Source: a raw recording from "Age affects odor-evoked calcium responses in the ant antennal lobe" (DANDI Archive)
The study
The authors image odour-evoked calcium in the antennal lobe of living clonal raider ants (Ooceraea biroi), asking whether odour coding differs between two-week-old, nurse-like and two-month-old, forager-like workers. Ants received five general odorants, two alarm pheromones or paraffin oil solvent; odours were at 3% or 48%.

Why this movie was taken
It is one recording of many in that comparison, not chosen for what it shows. A 61-day-old clonal line B worker received 48% propionic acid, a general odorant, triggered from 2.4 to 7.4 s. GCaMP6s reports calcium in Orco-positive olfactory sensory axons in the glomeruli. Right antennal lobe, two-photon; up is lateral, right is anterior, though the picture may be rotated or mirrored. Top row: mean of 4 planes 25-70 µm deep; bottom row: mean of 4 planes 85-130 µm deep. Left: fluorescence, contrast set per row. Right: dF/F against the first 3 volumes (dark grey none, brighter a rise, black a fall). 40 volumes, 1.21 s apart, 0 to 47.18 s; 0.385 µm pixels. Only 8 of 33 planes are used, so other glomeruli are missed. Planes were aligned in x and y only: depth shifts can cause flicker or lobe-wide mottling, and bleaching slow dimming.

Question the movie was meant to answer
Does calcium in the glomeruli change around the propionic acid stimulus, and if so where, when and for how long?

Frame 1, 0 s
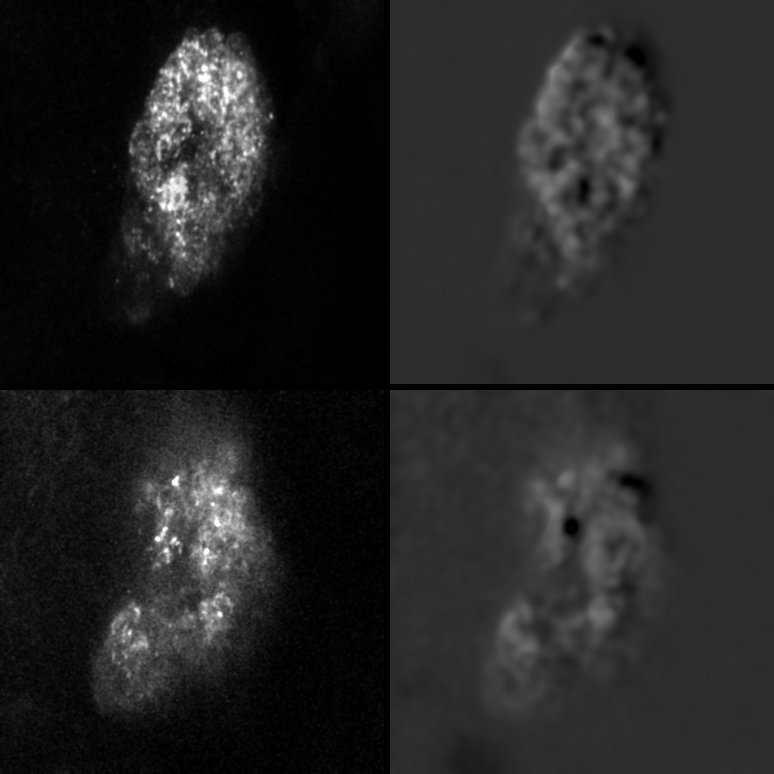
Sensory neurons in the ant's antenna send axons into the antennal lobe, where those expressing the same odorant receptor generally converge on one glomerulus. Clonal raider ants have about 500 glomeruli, so an odour's identity can be encoded by which ones its receptors activate. Odour gating of receptor-Orco channels depolarises the neuron, and spikes open calcium channels in its terminals, driving transmitter release onto projection neurons and local interneurons. GCaMP6s reports that presynaptic calcium here; the downstream neurons are unlabelled.

The superficial planes cut a dense oval of granular axon terminals around a dimmer interior, with one especially bright glomerulus-sized patch. The deeper planes show sparser clusters, including a separate rounded lobule at one end. Resting brightness mixes indicator level, axon density and basal calcium, so bright patches need not be active.

Propionic acid arrives in about 2.4 s, so this is the unstimulated state. The faint dF/F rise spread through the labelled neuropil, with a few dark spots, probably reflects depth shift or early bleaching within the three-volume baseline, rather than odour coding. In flies many acids act through ionotropic receptors that do not need Orco, so a sparse response, or none, would be plausible here.

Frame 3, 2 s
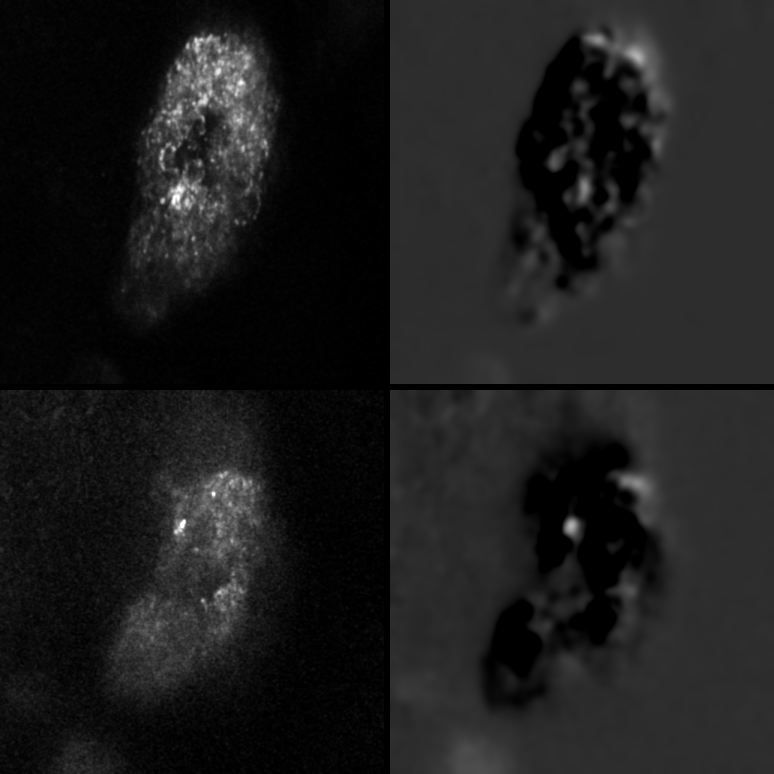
The whole antennal lobe has probably moved in depth, and has also begun to slide sideways, as the propionic acid trigger begins, so the apparent fall in GCaMP6s is not a credible calcium drop. Between 1 and 2 s different tissue enters both sets of planes: the superficial neuropil shows a larger dim core and more of its tapered end, while the deep rounded lobule loses its granular terminals. The superficial oval shifts about 4 µm toward its broad end and one flank, and the deep clusters about 6 µm the same way. Axon terminals cannot rearrange within a second, and such a lobe-wide loss would be unlikely from odour inhibition. The brain probably moved so that the planes cut deeper, perhaps through muscle contraction or haemolymph movement; whether the ant reacted to the stimulus or moved by chance is unclear.

The small dF/F rises, including one compact deep spot and a thin rim along the broad end, sit where dark spots were before, as expected if displaced structures entered those places. This displaced third volume belongs to the baseline, so it explains the initial faint rise and dark spots better than bleaching. No odour-evoked glomerular response can be identified yet.

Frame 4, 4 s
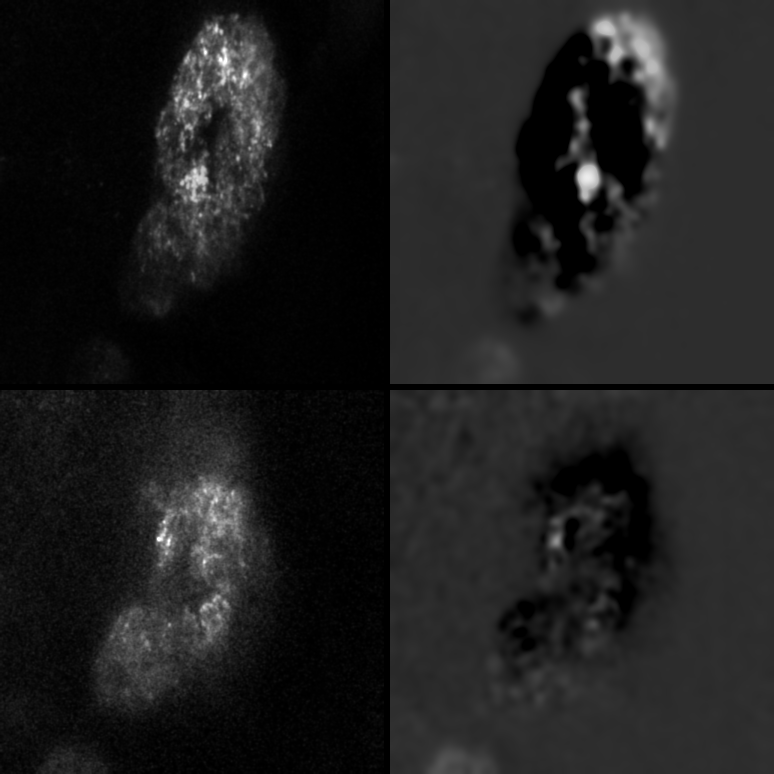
The brain is still moving while propionic acid is being delivered, and this motion can account for nearly all the apparent GCaMP6s change. The superficial neuropil has slid further toward its broad end, about 9 µm from rest, carrying the bright glomerulus-sized patch most of its own width. The strong dF/F spot is where that patch now lies, and the rise along the broad end marks axon terminals entering formerly empty space.

The deeper clusters and rounded lobule, which had slid with the rest at 2 s, are already back within about 1 µm of their resting place. If the shallow planes are scanned first, the lobe probably swung home partway through this volume, although a tilt is possible. The deep terminals have regained some of their granular texture and the dF/F fall there has shrunk, supporting the earlier reading that tissue left the planes rather than losing calcium.

The patch could also contain a real presynaptic calcium rise, but a bright resting glomerulus moved onto dimmer tissue would look the same. A response would have to follow the glomerulus itself and outlast the movement; so far none is established.

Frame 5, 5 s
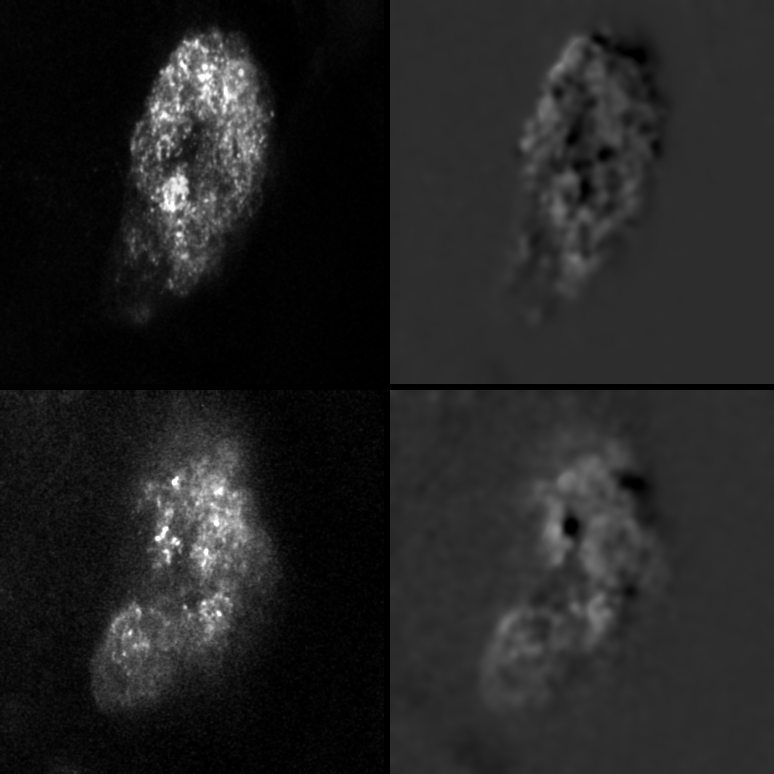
The antennal lobe has largely returned to its resting position while the odour is still on, and no whole glomerulus stands out with a strong calcium response. The superficial axon terminals have regained their compact oval around a dim core, and the large dF/F fall has vanished with the return. The bright glomerulus is back in place and no brighter than at 0 to 1 s, so the intense spot at 4 s was most likely this glomerulus displaced onto dimmer tissue.

In the deeper planes, the rounded lobule and neighbouring clusters have recovered their granular terminals. Their mild, broad rise comes from the displaced volume in the baseline, which lowered the reference for tissue that has now returned: against the terminals at 0 to 1 s, the deep neuropil is unchanged on average. The persistent dark deep spot fits the same cause, lying about where displaced structure sat at 2 s.

One small exception remains. A compact spot of terminals beside the deep cluster nearest the lobule is about 30% brighter than before the odour. It is smaller than a glomerulus, so it could be a few axon terminals filling with calcium, or a bright branch newly cut as the lobe settles. It would need to persist through the odour to count as a response.

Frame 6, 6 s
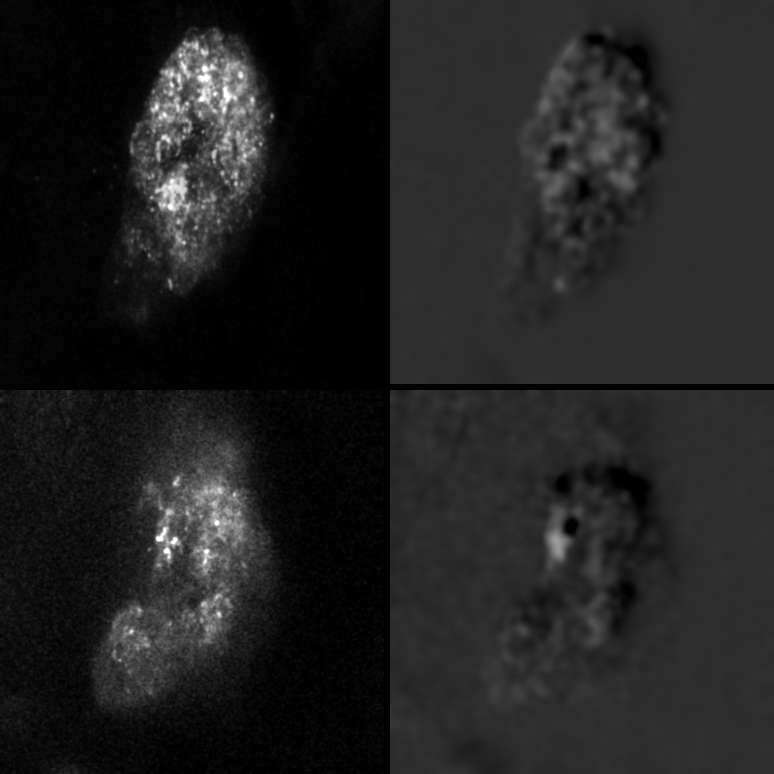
The antennal lobe has slipped slightly in depth again while propionic acid is still on, dimming most deep terminals without producing a convincing response. The mild rise that covered the deep planes has mostly faded, including in the rounded lobule, and the compact bright spot beside the cluster nearest the lobule has gone, so neither outlasted the recovery. Falls now line the deep neuropil's upper and outer margins, where some terminals have dimmed, and the superficial tapered end has also lost signal, as expected if tissue left the planes.

Against that decline, the compact group of bright terminals on the deep neuropil's inner side stands out in dF/F. This is largely a contrast with its surroundings: compared with 0 to 1 s, the group has held nearly constant while the deep neuropil lost about 17%. The same terminals were missing from their place in the displaced third volume, which lowered their reference and made them look raised. A weak presynaptic calcium entry offsetting the loss cannot be excluded, but this is no longer a strong candidate.

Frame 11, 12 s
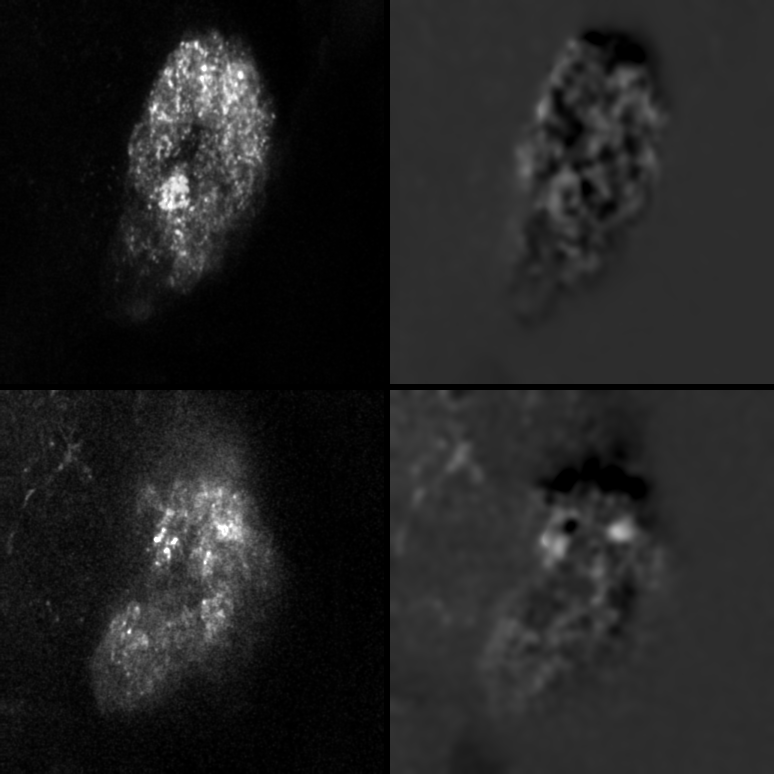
The antennal lobe is now seated at a different depth, and neither bright deep site behaves like a clear propionic acid response. The inner cluster of terminals stays raised in dF/F through odour offset at 7.4 s and at 12 s, but it keeps within about 6% of its brightness at 0 to 1 s throughout. Its apparent rise therefore belongs to the baseline, not to lingering presynaptic calcium.

A second compact rise emerges across the deep neuropil by 11 s and reaches nearly 40% above the pre-odour terminals at 12 s, about 4 s after offset. This one is a real gain in brightness. A delayed or spontaneous calcium rise in one glomerulus is possible, but it brightens as the neighbouring margin abruptly loses signal, suggesting displacement.

Thin branched processes outside the lobe enter the deep planes by 8 s and change form at 12 s, too fast for growth. They are probably axons or air-filled tracheae newly crossed by the planes. The bright superficial glomerulus shows no distinct rise above its mottled surroundings.

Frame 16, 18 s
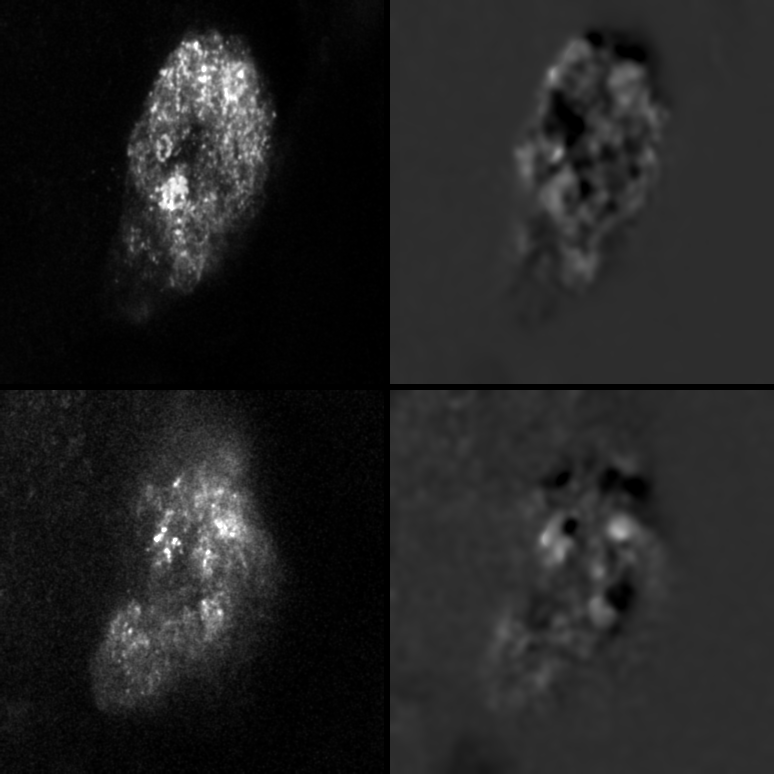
The antennal lobe is still drifting slowly in depth, and nothing here looks like a delayed propionic acid response. In the superficial planes, beside the dim core, axon terminals that until now formed an open arch join into a closed small ring from 16 s onward. This is probably a small glomerulus cut across, with Orco-positive terminals around a less labelled centre. Calcium entry could brighten existing terminals, but an arch completing itself within a volume while the branched processes outside the lobe fade from the deep planes fits a change of depth better. That fading also supports the view that those processes had merely crossed the planes.

The second deep site stays about a third brighter than before the odour, some 11 s after offset, while the inner site remains close to its pre-odour level. GCaMP6s alone would not usually hold a brief response this long, so misplacement remains likelier for the second site, although sustained firing is possible. The deep margin's loss waxes and wanes, and by 18 s a new rise sits directly against a fall deeper in the lobe, the paired pattern expected when one terminal cluster shifts in or out of the planes.

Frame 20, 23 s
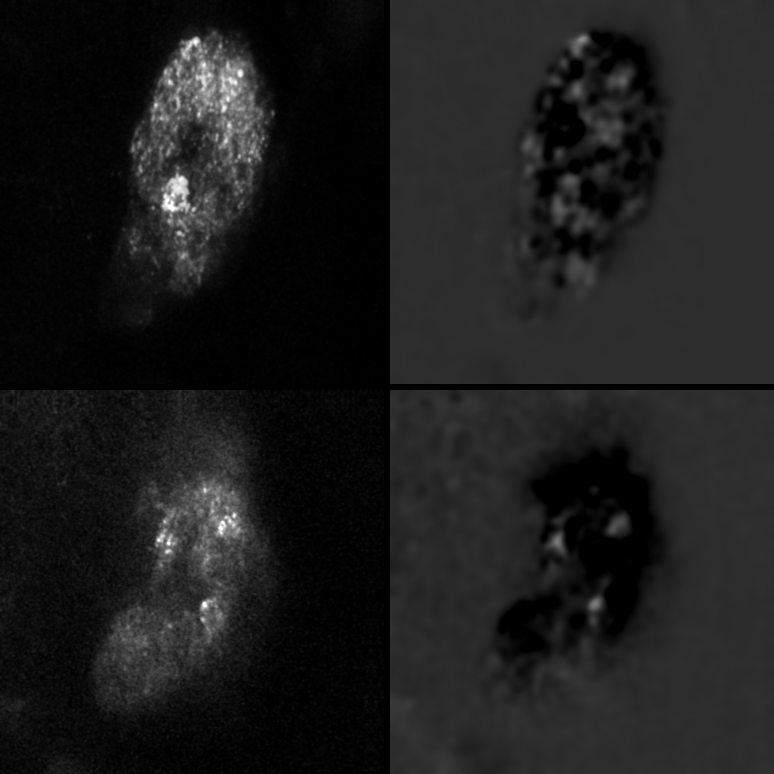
The antennal lobe has abruptly shifted in depth again, about 16 s after propionic acid ended, so the sweeping GCaMP6s loss is not a believable calcium fall. Until 22 s the lobe only wavered: superficial mottling at 19 s reversed by 21 s, and the deep sites stayed raised. Then, within one volume, the rounded lobule loses its granular terminals, the deep neuropil dims around its margins, and the small superficial ring of terminals disappears as the dim core widens. Losing the ring so suddenly supports the view that it came and went with depth.

This resembles the displacement at 2 s, showing that such jumps can occur without odour, which weakens the idea that the first was a reaction to the stimulus. Muscle contraction or haemolymph movement remains probable.

Compact remnants of the three raised deep sites survive among bright terminals. Those clusters may span more depth, or hold raised calcium, but they show no odour-locked decay.

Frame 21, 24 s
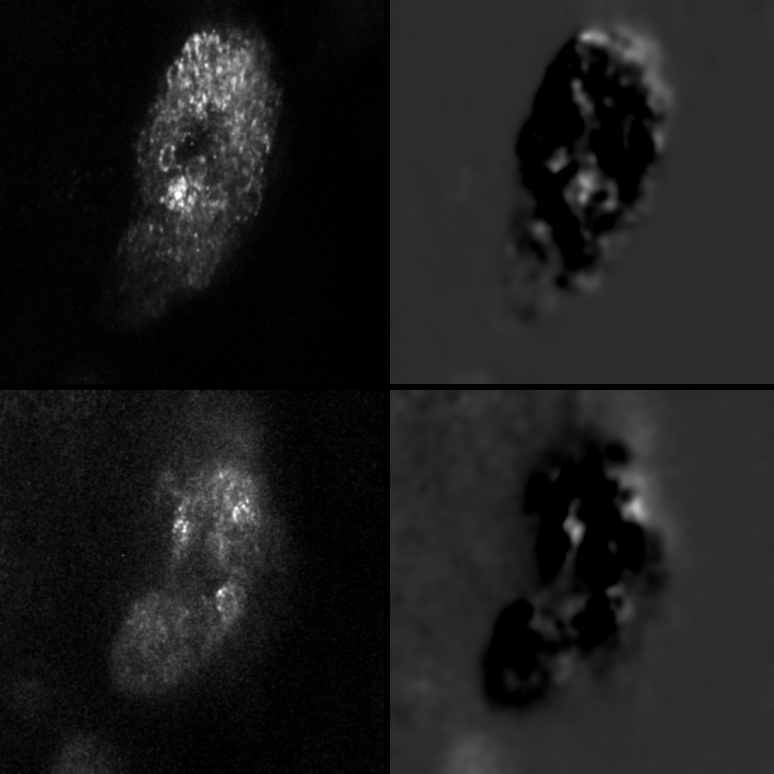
The whole antennal lobe is now sliding sideways as well as sitting at a different depth, about 17 s after propionic acid ended, so the wider GCaMP6s loss is still motion rather than falling calcium. In the deep planes, the three bright terminal clusters and the rounded lobule all shift together in the same direction, keeping their spacing. The dF/F rises move with the clusters toward the leading edge, while the vacated tissue turns to a fall, so their strength now mostly reflects bright terminals lying over dimmer reference tissue.

The superficial oval shifts less, with a rise along its leading rim. The small ring of terminals reappears beside the dim core, and the bright glomerulus changes from a rounded patch to a compact core with scattered terminals, as expected if both are cut at another level. The deep lobule remains smooth, so the two depths are displaced unequally, probably by tilt or by movement during the scan. No odour response can be read here.

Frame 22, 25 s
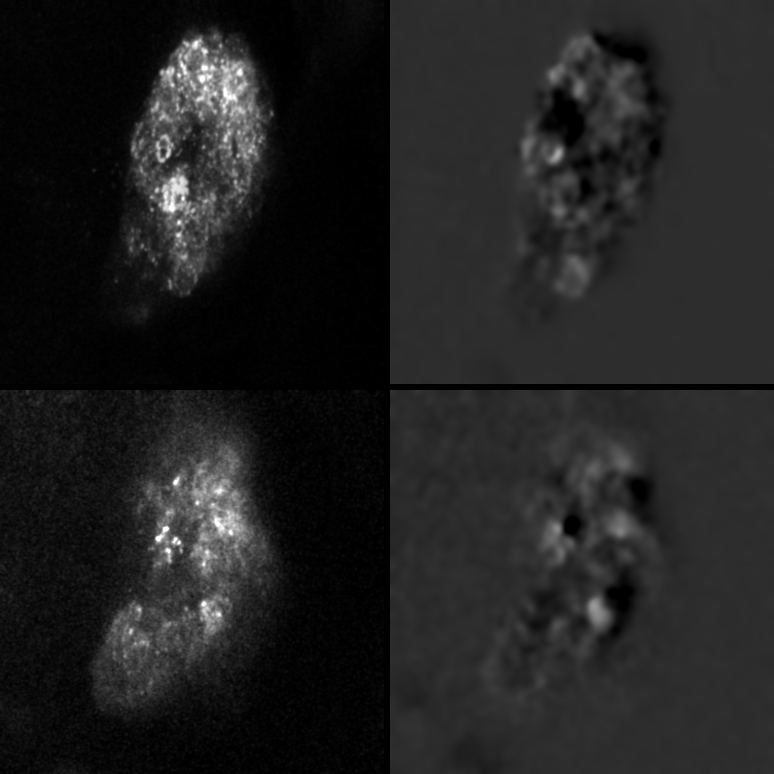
The antennal lobe has swung back within one volume, about 18 s after propionic acid ended, so the lobe-wide GCaMP6s recovery is tissue returning to the planes rather than calcium refilling the terminals. The deep clusters and rounded lobule move back together, to within a fraction of a micrometre of where they rested, and the lobule regains its granular terminals as its deep fall almost vanishes. This excursion, seen at 23 and 24 s, lasted about as long as the one at 2 to 4 s. That suggests a recurrent body movement, perhaps a muscle contraction, that does not need odour.

The return is complete sideways but probably not in depth. The deep cluster nearest the lobule shows the strongest rise, directly against a fall, as expected if a different level of its terminals is now cut. The inner cluster only looks raised because of the displaced volume in the baseline, which also left the compact dark spot beside it. Superficially, the ring of terminals sharpens and a rounded rise appears at the tapered end, probably another glomerulus newly cut by the planes. A spontaneous calcium rise there is possible, but its appearance with the movement favours displacement.

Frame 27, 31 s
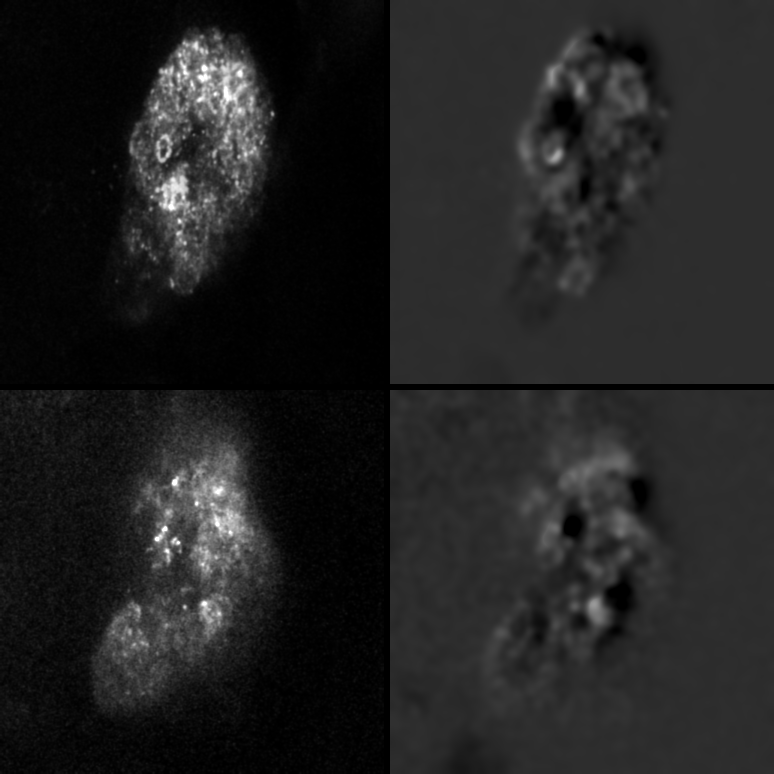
The antennal lobe has settled after its second excursion at its resting place sideways, but probably at a slightly different depth, and about 24 s after propionic acid ended no glomerulus shows a new, sustained calcium response. The superficial ring of terminals and the bright glomerulus hold their shape and place throughout. The raised deep cluster nearest the lobule stays pressed against its fall, with both nearly fixed since the return at 25 s, as expected if another level of these terminals is now cut rather than calcium being held for this long. The second deep site, raised from 11 to 22 s, has meanwhile fallen back close to its pre-odour level; that change came with the excursion, so it says little about calcium clearance.

The broad rise along the deep neuropil's upper margin appears at 27 s, drops across the deep planes at 29 s and returns by 30 s. Such a shared dip suggests slight depth wavering, not independent activity in several glomeruli.

The rounded rise at the tapered end weakens to a thin outline by 31 s. A spontaneous calcium rise decaying there is possible, but an outline fits a glomerulus cut at a slightly different level. The lobule likewise shows a faint raised rim around a dimmer interior.

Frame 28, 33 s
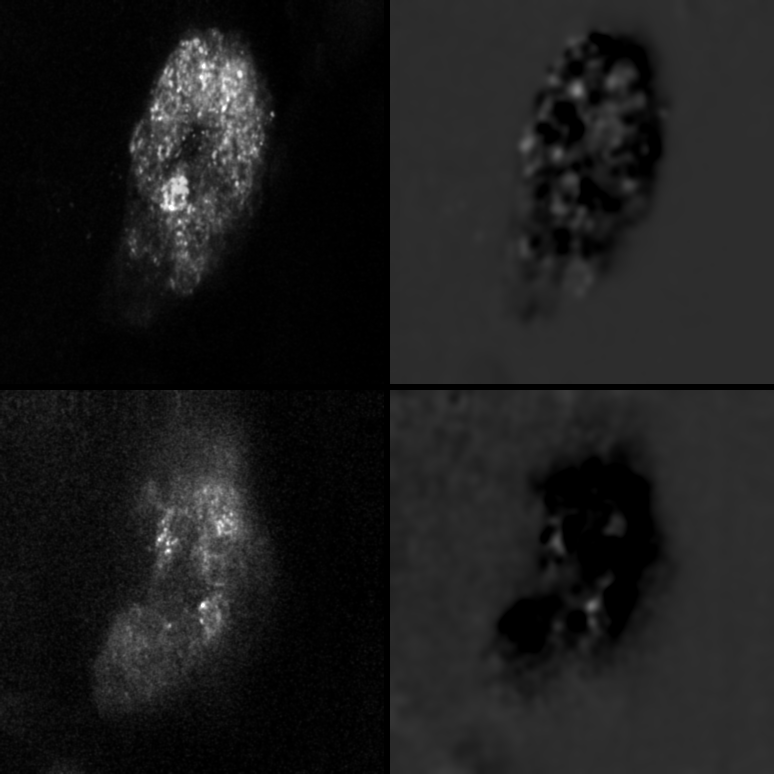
The antennal lobe has jumped in depth for a third time, about 25 s after propionic acid ended, so the widespread GCaMP6s loss is again tissue leaving the planes. Within one volume, the rounded lobule turns smooth, the deep neuropil loses most of its upper and outer terminals, and the superficial ring dims and breaks up as the dim core opens, much as at 23 s, when the ring was lost altogether. Inhibition by local interneurons could lower presynaptic calcium, but it would not replace one arrangement of terminals with another, as happens in the inner deep cluster.

The lobe's outline and the bright glomerulus barely move sideways, so this displacement is mainly in depth so far. Small rises survive only at the three deep clusters, which probably extend through more depth. At the tapered end, the outlined rise becomes a faint filled patch, supporting a glomerulus cut at another level. Two jumps well after the odour favour a recurrent body movement, though their spacing is irregular.

